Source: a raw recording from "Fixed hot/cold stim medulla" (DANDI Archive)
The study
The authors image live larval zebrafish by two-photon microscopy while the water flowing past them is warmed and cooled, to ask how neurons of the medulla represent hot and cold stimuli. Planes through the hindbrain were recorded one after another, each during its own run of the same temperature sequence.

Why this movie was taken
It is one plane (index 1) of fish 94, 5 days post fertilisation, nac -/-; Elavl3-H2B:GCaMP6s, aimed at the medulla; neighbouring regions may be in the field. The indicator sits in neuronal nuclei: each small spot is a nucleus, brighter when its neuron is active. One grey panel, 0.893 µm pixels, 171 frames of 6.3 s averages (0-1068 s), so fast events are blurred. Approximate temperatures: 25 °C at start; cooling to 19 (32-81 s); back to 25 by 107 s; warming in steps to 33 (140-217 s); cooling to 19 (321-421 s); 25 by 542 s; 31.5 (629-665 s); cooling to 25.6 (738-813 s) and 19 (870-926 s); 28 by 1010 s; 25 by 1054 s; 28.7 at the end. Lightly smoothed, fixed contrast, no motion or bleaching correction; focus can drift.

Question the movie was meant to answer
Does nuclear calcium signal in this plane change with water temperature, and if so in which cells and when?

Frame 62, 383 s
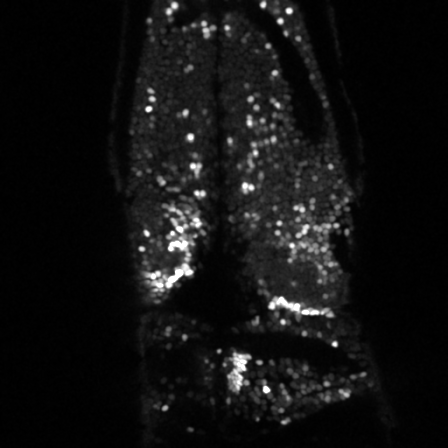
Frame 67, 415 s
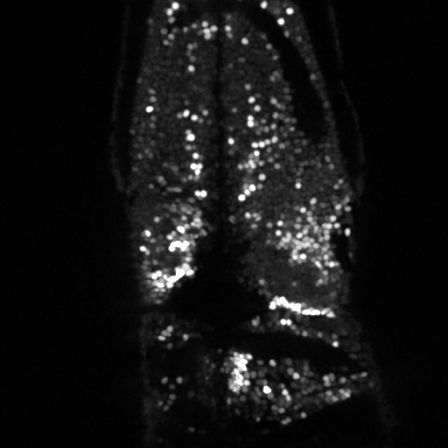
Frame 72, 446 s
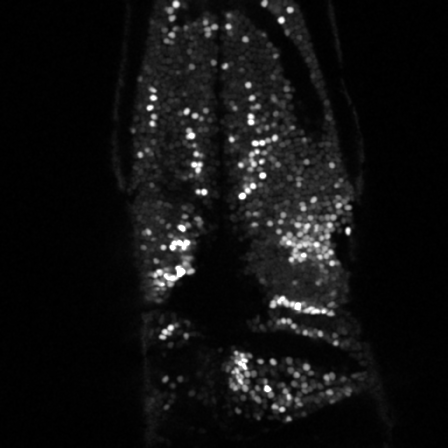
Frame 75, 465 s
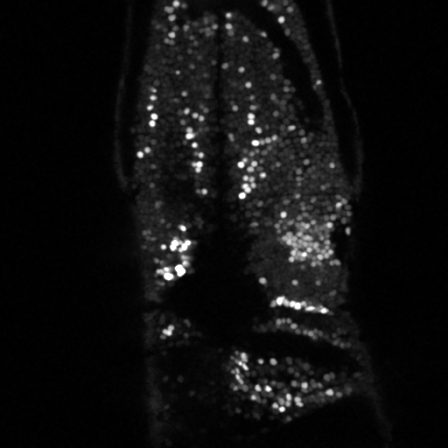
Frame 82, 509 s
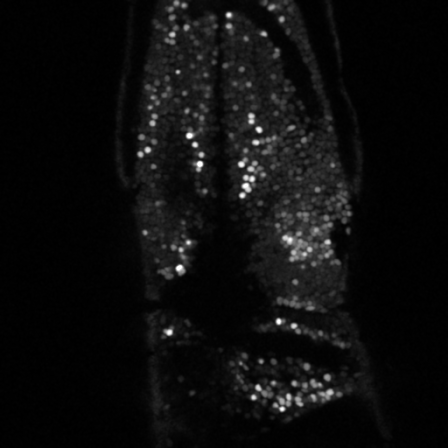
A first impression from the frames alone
The lateral patch follows temperature with strong hysteresis, and rewarming acts as an off-switch. The patch fills while water cools through about 22-24 °C, persists with partial decline through the hold near 19 °C, then is almost silent when water has warmed only to about 21-22.5 °C (frames 82-85 and 156-158). The first rewarming also quenches it (frames 15-20). Neither absolute temperature nor elapsed time in the cold explains the abrupt loss. Other work describes neurons sensitive to temperature level and change; this pattern would suit cold drive multiplied by, or inhibited by, a warming signal. Indicator lag would delay the fall, so it cannot create this direction of hysteresis on warming, though it would also delay filling on cooling. A tissue shift near 521 s contributes to one of the events.

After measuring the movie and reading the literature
Cold-active hindbrain cells go dark on rewarming
In one zebrafish larva, a patch of hindbrain cells that lights up as the water cools goes dark after about 2 to 4 °C of rewarming from a cold hold, which may only mean that the cells have adjusted to recent temperature, though a separate "off" signal from warming is not ruled out.

What speaks against the claim comes first. The only other fish in which the same patch could be found, fish 90, shows a weak or absent loop in the long episode and reversed loops in the other two. In the first episode of this movie, cooled and rewarmed without a hold, there is no loop (10 of 26 nuclei). And no step test from held cold exists here, so the cause is untested.

What is seen is nonetheless clear in this fish. A dense patch of nuclei brightens on every cooling, keeps part of its glow through both cold holds, then goes dark within about 25 s of rewarming. At 22 °C it is brighter on the way down in 25 of 26 nuclei in the second episode and 24 of 26 in the third. The fall is not the fading already under way: decay takes 109-345 s in the holds and 7-8 s on rewarming. Frame averaging and indicator lag, applied to a fixed tuning curve, push the loop the other way. Dimming of quiet tissue and slight focus or position change inflate the fall but, when divided out, leave the loop in 22 and 24 of 26 nuclei.

Biologically the likeliest account is that these cells judge cold against recent temperature. After a minute near 19 °C they have partly reset, so a few degrees of warming is already warm; after 32 °C water, they begin to fire near 25-27 °C although they are quieter at steady 25 °C. Such adaptation is the best of five models in 19 of 26 nuclei, and adding a warming gate helps it in 1 of 26; gates that halve the drive or more would mostly have been noticed, weaker ones not. But when the rewarmings are left out of the fit, adaptation (0.87) does no better than fatigue plus a warming gate (0.89), and trained on the second episode alone it predicts the first poorly (0.47). So the off-switch is not needed, but not excluded; I give adaptation 65% and a gate 20%.

Cold-selected cells in other places show the second-episode loop in 4 of 5 other movies, but in the third episode only in fish 94. Timing of the water at the fish is uncertain, so loop widths should not be compared between sessions.

The nearest known result is a model and recordings of mammalian cold endings that adapt, fall silent on reheating and show hysteresis from a shifting threshold (PMC4591370). Only the place is new, and whether these cells inherit the behaviour from afferents is inference. No paper from this dataset was found.

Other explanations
1. Warming acts as an off-signal or gate: about 20%. For: fatigue plus gate equals adaptation on held-out rewarmings (0.89 vs 0.87); a gate improves the fatigue model on the patch (BIC 632 to 604) and in 13/26 nuclei; if the fish lags the logged temperature by 10 s, a gate also improves the adaptation model (R2 0.936 to 0.945), still below 0.952 at zero lag. Against: fatigue plus gate is best in 0/26 nuclei; event 1 warmed faster (5.6 °C in 26 s against 5.9 in 41 s) with no raw loop.
2. Output fatigue on fixed tuning without a gate: about 5%. Held-out 0.66 on all patch rewarmings.
3. Logged vs actual temperature at the fish: adds to loop size; alone about 10%. No single lead closes all loops: about 20 s for event 2, 8-10 s for event 3, 0-2 s or less for event 1. Reversed loops in fish 90 suggest session-dependent timing.
4. Focus shift or thermal dimming: contributes; normalised nuclei keep the loop 22/26 and 24/26.
5. Indicator lag, 6.3 s averaging, gamma, fixed contrast: averaging plus 5 s lag applied to a fixed tuning curve gives more signal on warming than cooling in all three events (1.3 vs 1.9-2.3), the opposite direction. Not the cause.

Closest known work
Nearest opened: PMC4591370, mammalian cold nerve endings and a TRPM8 model: firing rises on cooling, adapts, falls silent on reheating, with hysteresis caused by slow desensitisation shifting threshold colder. Same: response shape, loop direction, a threshold-shift account. Differs: mammalian periphery. Left as new: only the place (nuclei of a larval zebrafish hindbrain patch, strong in one fish).
PMC7272120 (opened): mouse C-fibres whose cool-driven firing is silenced by warming, including from 22 °C. Differs: periphery, no history loop in the passages read.
PMC10624821 (opened): fly projection neurons from thermometer-like to rate-driven. Differs: insect.
PMC9946826 (not opened; abstract): mouse cortical cooling and warming neurons. PMC4843090 (not opened; abstract): insect thermoreceptors excited by cooling, inhibited by warming.

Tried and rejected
Fixed tuning with free time lag: R2 at most 0.846. Gate on fixed tuning without fatigue: 0.824. Temperature plus rate: 0.938, close to adaptation, constants at search limits, so not excluded as a description. Frame averaging and lag as cause: opposite direction. Sideways slip as full cause: rejected. Skin as brightness reference: too dim at 2-3 units. Held-out and event-2-only prediction did not separate gate from adaptation. My earlier held-out 0.92 was for cold-selected nuclei across the plane, not the patch; the patch value is 0.87.

